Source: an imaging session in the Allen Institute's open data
# When a running mouse brakes for a new picture, its visual cortex briefly goes quiet

By the official score this mouse was poor at its task. It was meant to lick whenever a flashing picture changed, and it did so in time on only 26% of changes. Its legs tell another story. It ran about two kilometres in the hour, and at three changes out of four it came to an abrupt halt.

Each halt left a large mark on primary visual cortex. The new picture set off a burst of activity. Then, as the mouse braked, activity fell to about a third of normal, and the next flash barely raised it. When the mouse ran on through a change, the burst came but the lull did not. Much of what looks like a slow aftermath of the picture change therefore goes with the animal's reaction to it.

## The circuit and the experiment

Primary visual cortex receives signals from the eye by way of the thalamus. They arrive mainly in layer 4 and pass up to layers 2 and 3, which feed higher visual areas. Running is known to strengthen visual responses here (Current Biology 2013, PMC3661981) and to alter those of the thalamus (Nature Communications 2018, PMC6242985).

This session followed 3,947 neurons in a six-month-old female mouse, held by the head and free to run on a disc. They lay in one column, 400 µm wide, sampled at eight depths from 47 to 324 µm about 9.5 times a second. Excitatory and inhibitory neurons alike carried the calcium indicator jGCaMP8s, concentrated in their cell bodies, and the two classes cannot be told apart here. The depths probably run from the lower edge of layer 1 into layer 4 or slightly beyond. Below, "fluorescence" means the percentage rise above a cell's baseline, and "activity" means firing inferred from it.

The mouse was still in training on natural pictures. One of eight flashed for 250 ms, followed by 500 ms of grey, and repeated until another replaced it. A lick 150 to 750 ms after the change earned water. There were 308 changes in the hour, 12 of them with free water. Five minutes of plain grey came before and after, and a film closed the session.

## The mouse reports changes by stopping

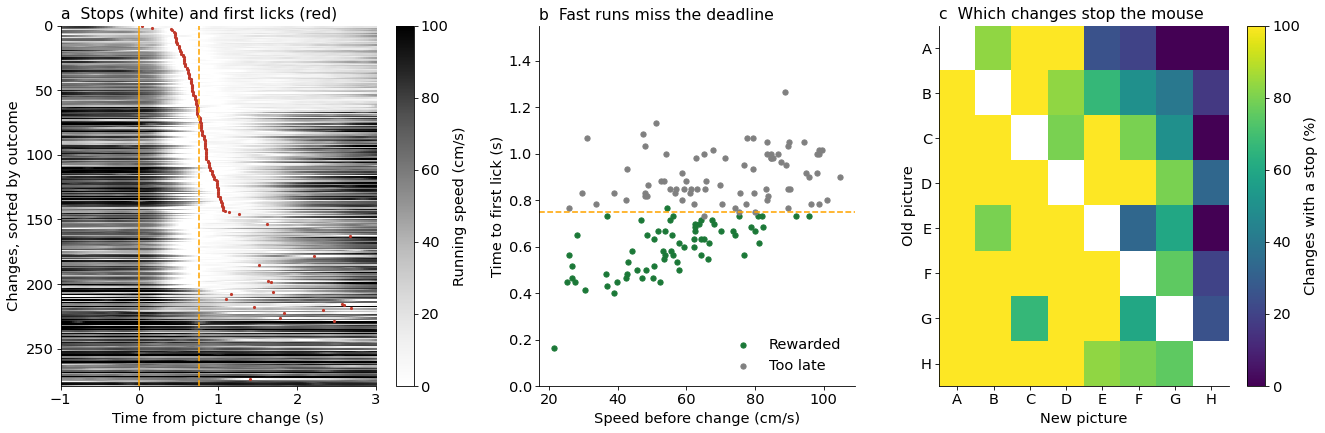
The mouse was running at 279 of the changes on which it could earn water, at a median of 64 cm/s. On 206 of them (74%) it stopped, meaning that it lost three quarters of its speed within 0.9 s. It stopped on only 4 of 41 sham changes, where the picture stayed the same. Braking was clear by 0.2 s, and speed had halved by about 0.3 s (panel a).

Licking had to wait: 98% of lick bouts began below 20 cm/s. The median first lick after a stop came at 0.77 s, just past the deadline, and faster running meant later licks (correlation 0.54, panel b). At 20–50 cm/s the mouse earned water on 37% of changes, and above 75 cm/s on only 11%. Its rate of stopping fell much less, from 79% to 68%.

Of 210 running trials scored as misses, 137 contained a stop. The mouse licked late on 77 of these and did not lick on 60. The likely explanation is a fixed sequence of brake first, lick second, which takes too long from a sprint. Comparing hits with misses in this animal would mostly compare one detected change with another.

## Braking comes with a lull through the whole column

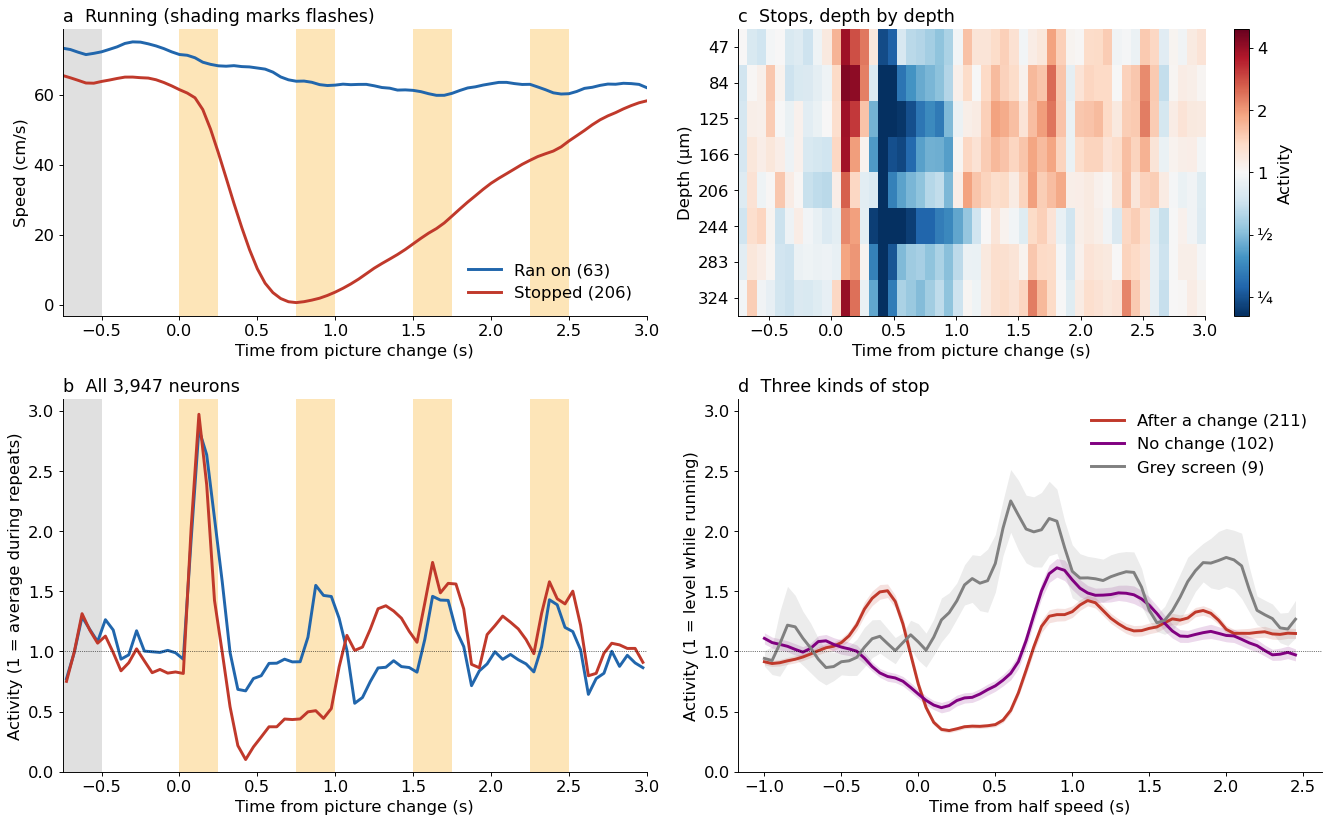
The initial burst peaked at about three times average activity whether or not the mouse stopped (panel b). The two outcomes parted at about 0.2 s, roughly when the wheel began to slow. From 0.4 to 0.7 s, activity on stops was 36% of its usual level for that part of the flash cycle. On the 63 changes where the mouse kept more than half its speed, it was 94%. During the next flash the figures were 53% and 107%. The lull lasted about 0.7 s and gave way to a rebound, to 145%. The rebound came from unrewarded stops (170%) and was absent when the mouse got water (93%).

Every depth took part (panel c). Judged by fluorescence, 58% of neurons were significantly suppressed and 17% were enhanced, though only about 4% clearly fired more. The lull was deepest at 244 µm, where activity fell to 20% and 83% of neurons were suppressed.

Neither water nor licking was needed, since activity fell to 30% on stops without a lick. Nor was a new picture. On 102 stops made while the picture stayed the same, activity fell to 61% (panel d), and among these harder braking went with a deeper fall. Much the same cells were affected by both kinds of stop (correlation 0.90 across cells). High speed was not needed either: on 14 changes that halted the mouse from only 5–20 cm/s, activity fell to 27%.

A jolt that moved the brain out of focus should dim quiet cells as well as busy ones. Instead, raw brightness fell by 0.2% in the quietest tenth of neurons and by 7.7% in the busiest tenth. The same cells lost a great deal of signal when their preferred picture was showing and far less with their least preferred. The eyes cannot have been fully shut either, because the weakened response to the next flash still identified the picture 96% of the time.

Losing the boost that running gives can explain only part of the lull. When the mouse had been standing for at least two seconds, activity was 81% of the running level during flashes and 117% between them. Cells at 244–283 µm did depend on running, falling to 58% and 84%, but the upper cells were more active at rest. And nine stops on the plain grey screen brought a rise instead of a lull (panel d). Those stops were few and less than half as sharp, so the difference could lie in their force, their purpose or the absence of pictures.

The lull thus goes with the moment of stopping in the task more than with standing still. One guess is that the command to halt briefly withdraws thalamic drive or recruits cortical inhibition. A squint or eye movement during braking could also contribute, and eye measurements were not available.

## Repetition weakens the early response most in the upper layers

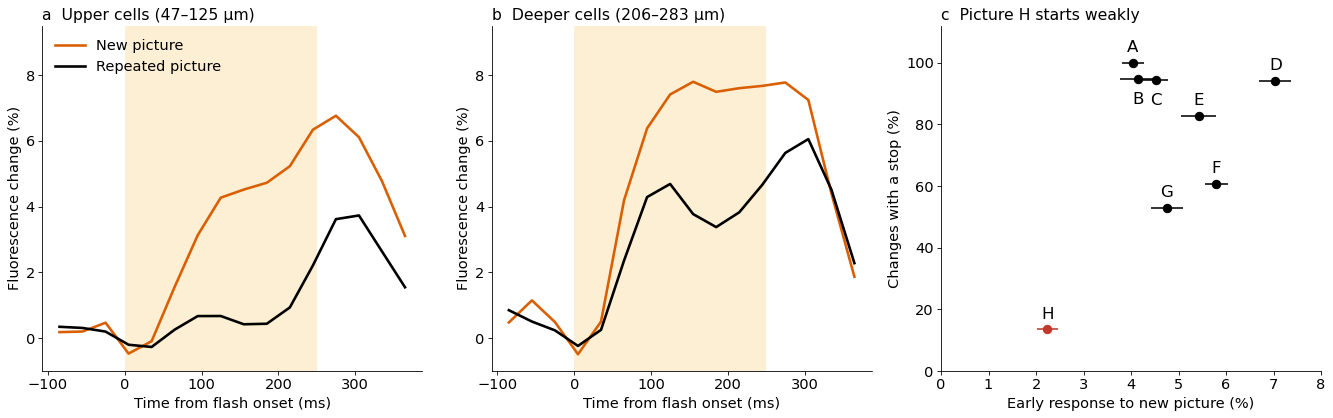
A repeated picture drove two waves, one peaking near 125 ms and another near 300 ms, just after the picture vanished. Cells at 206–283 µm showed both. In cells at 47–125 µm the first wave came at the same time but was faint (panels a and b). Only 10% of these upper cells gained more than ten points of fluorescence that early for any repeated picture, against 52% of the deeper cells.

A new picture restored the first wave. At 125 ms, fluorescence in the upper cells had risen by 4.3% for a new picture and 0.7% for a repeat. In the deeper cells the rises were 7.4% and 4.7%. Stray light from the screen shifts these values by about half a point. Early activity was about three times greater for a change in the upper cells, against 1.5 times in the deeper ones. This precedes braking.

One presentation produced most of the adaptation. On trials where the mouse ran on, so that no lull intervened, the upper cells' early response had lost three quarters of its size by the second flash. The extra response to change was also tied to particular pictures. Only three neurons, all at 47–84 µm, added more than ten points of fluorescence for a change to every one of the eight.

A change added a similar absolute amount in the two groups, and the upper cells stood out because they did so little otherwise. The difference lasted through the whole flash. The rise that a cell's best picture evoked was 2.4 times larger for a change in the upper cells and 1.4 times larger at 244–283 µm. The ratio climbed back to 2.0 at 324 µm, so adaptation was weakest near the probable input layer.

Modelling of this task has shown that synapses which weaken with use can hold the memory of the last picture (PLoS Computational Biology 2021, PMC8480767). That would fit here if a repeated input still fires the deeper cells but lifts few upper cells past threshold before inhibition arrives. Widespread early firing in the upper layers would then mean, in effect, that the picture has changed.

## The cortex identifies pictures that the mouse ignores

The mouse's failures were lopsided (first figure, panel c, where pictures are lettered by how often their arrival stopped it). It stopped for only 5 of 37 changes to picture H, yet for 30 of 33 changes away from H. The pictures formed a rough ranking. With the ranking taken from one half of the session and tested on the other, steps up it stopped the mouse 94% of the time and steps down 55%. Similarity between two pictures cannot explain this, because it is the same in both directions. Such asymmetry is known in this task (PMC8480767).

The column did not confuse the pictures. Its first 150 ms of response identified the new picture on all 63 changes that the mouse ran through, in tests on held-out trials.

What H lacked was a strong, generic onset. Its early response averaged 2.2% fluorescence, against 4.0–7.0% for the others (third figure, panel c). A change detector built from the neurons' responses to the other seven pictures caught just 3% of changes to H. The same test caught 66–100% for each other picture. Once the detector had been given examples of H, it caught 81%.

A plausible guess is that the mouse reacts to a surge of early activity and makes little use of picture identity. That accounts only for H, a single picture that may simply have had less contrast. Pictures F and G evoked large early responses and stopped the mouse only 61% and 53% of the time. For a given pair of pictures, the early response was no larger on trials with a stop. The remaining failures probably arise in other parts of the visual field or further downstream.

## A fifth of the driven cells peak late in the grey gap

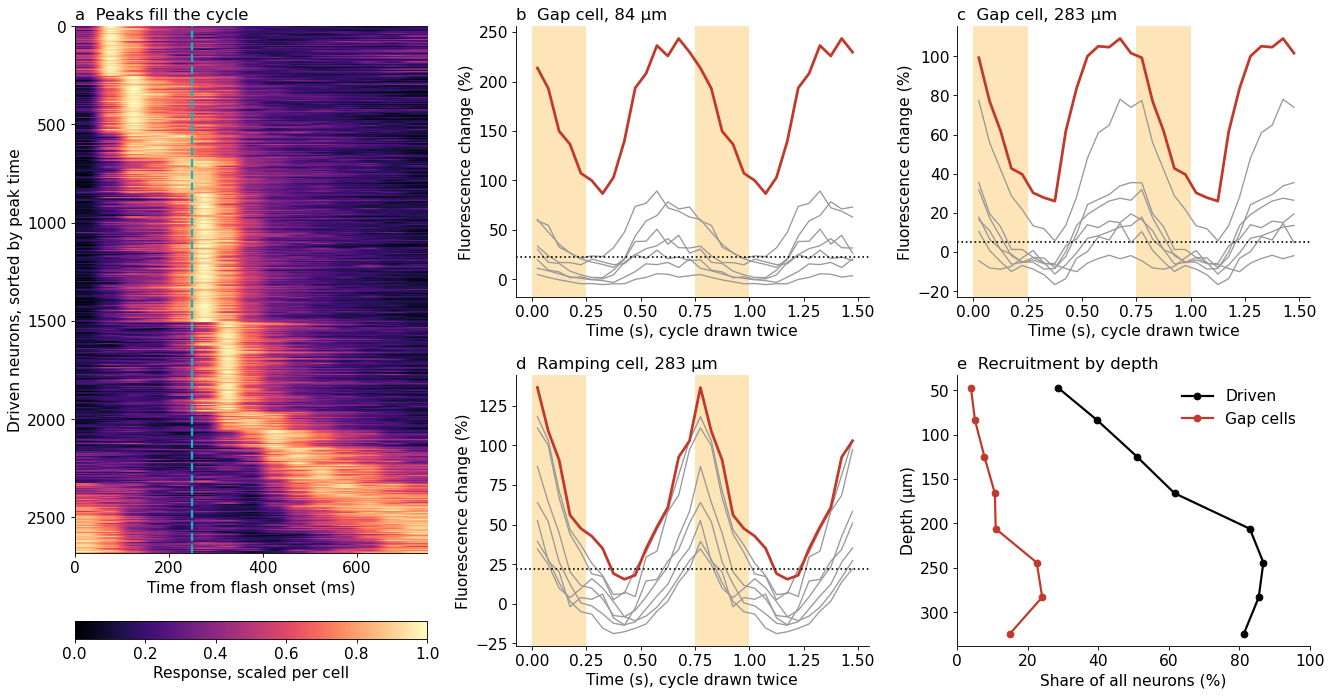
Repeated pictures drove 68% of neurons, counting those with a reproducible response above 10% fluorescence. The same test passed 3% when the timing was scrambled. The share rose from 40% at 84 µm to 87% at 244 µm (panel e), and the rise held among cells with equal measurement noise. A similar doubling with depth has been reported for gratings (eNeuro 2020, PMC7092962).

Most cells peaked in one of the two waves, but the rest filled the whole 750 ms cycle (panel a). Of the 2,681 driven neurons, 518 (19%) peaked in the grey gap, between 200 ms after the picture vanished and the start of the next response. These gap cells made up 27% of driven neurons at 244–283 µm and 14% at 47–125 µm. Their signal climbed during the gap, so it was not calcium left over from the flash. It also survived removal of the surrounding tissue's glow.

Most gap cells cared which picture had just gone. On held-out trials their median peak was 30% after their preferred picture and 7% after the others. It was also 7% on prolonged grey, so they were doing more than returning to a resting rate. For 85% of them, the preferred picture was the same in separate halves of the data.

The most extreme, at 84 µm, reached 244% in the gaps after picture A and at most 89% after any other (panel b; red is the preferred picture and the dotted line is prolonged grey). Each flash of that same picture pushed it back down. Two other superficial cells, about 90 and 190 µm away, had nearly the same pattern, and panel c shows a deeper gap cell. A different kind ramped up before every flash, whatever the picture (panel d).

Ramping between familiar pictures is known in VIP inhibitory neurons (eLife 2020, PMC7043888), and the unselective cell could be one. The selectivity of the others is more surprising. Electrode recordings in this task found that groups of cells active between pictures did not distinguish them, although some information about the picture outlasted the flash (Science Advances 2025, PMC12094227).

The gap cells may be rebounding from picture-specific inhibition, or responding to a negative afterimage. Either way, the last picture is represented in ongoing firing, as well as in any weakened synapses. Whether the mouse uses that trace is unknown. After their preferred picture, gap cells were strongly suppressed during stops, to 23% of their usual activity, and were back to 91% one flash later.

## Time and speed both turn down the upper layers

Between the first and last ten minutes, at matched running speeds, activity during repeated flashes fell by 23% at 47–125 µm, by 27% at 166 µm and by 15% at 206 µm. It was unchanged at 244–283 µm and rose by 11% at 324 µm. Between flashes, however, cells at 244–283 µm grew 34% busier, so by the end the flash stood out less from the background at every depth. Most of the decline in the uppermost cells came in the first twenty minutes. The focus moved by less than 1 µm. But the upper four planes also dimmed by 5–7% while the deeper ones hardly did, so an optical contribution remains possible.

The pattern of picture preferences drifted too. Neighbouring sixths of the session correlated at 0.86–0.90, and the first and last at 0.68. Even so, a readout built on the first sixth named the picture on 99% of flashes in the last.

Faster running did not mean more activity. Above 95 cm/s the upper cells were 44% less active than at 20–45 cm/s, whereas cells at 244–283 µm were only 11% less active. The loss was greatest between flashes, and in both groups the rise in fluorescence that each flash evoked was no smaller. Sprinting thus went with a quieter background and an intact visual response, although speed and arousal cannot be separated here.

Repetition, elapsed time and high speed all lowered activity most in the upper cells. One economical guess is that these cells sit far below firing threshold, so that a small loss of input costs them a large share of their output.

## On a grey screen, the same cells stay busy

Without pictures, and with the mouse still running, the column kept 75% of its task activity before the task and 93% afterwards. The upper cells were about as active on grey as in the task, whereas cells at 206 µm kept only two thirds of their activity. Cells that were busy on grey were also busy in the task (rank correlations 0.73 and 0.80, or about 0.6 allowing for depth and measurement noise). A few cells much preferred the blank screen. One at 84 µm averaged 90% fluorescence on grey and 13% during the task.

Spontaneous fluctuations faintly resembled the evoked patterns. With running and column-wide swings discounted, pairs of cells with very similar picture responses correlated at 0.02 before the task and 0.04 after. Pairs with opposed responses correlated at −0.01. These pairs lay in different planes and at least 30 µm apart sideways, so they were not one cell seen twice.

Summed over thousands of cells, such weak links were easy to detect. Activity varied along the picture-related patterns 4.3 times more than along scrambled patterns before the task, and 5.6 times more afterwards. Yet those patterns held under 1% of all the measured variation, and no full replay of a picture appeared. The best momentary match on grey was a correlation of 0.24, against 0.45 for a typical real flash.

Neurons with similar responses are known to connect preferentially (Nature 2025, PMC11981947), which could produce this structure. It was present before the day's first picture. Its later strengthening might reflect the hour's experience, or simply the higher activity of the deeper cells by then.

## What this session suggests

In this one mouse, the second after a picture change held two distinct events. The first 150 ms was visual: it identified the picture whatever the mouse did next, and its upper-layer part was about three times stronger when the picture was new. What followed depended heavily on whether the animal braked. The recording shows that braking and the lull go together, but cannot say whether one causes the other or both follow from the same decision.

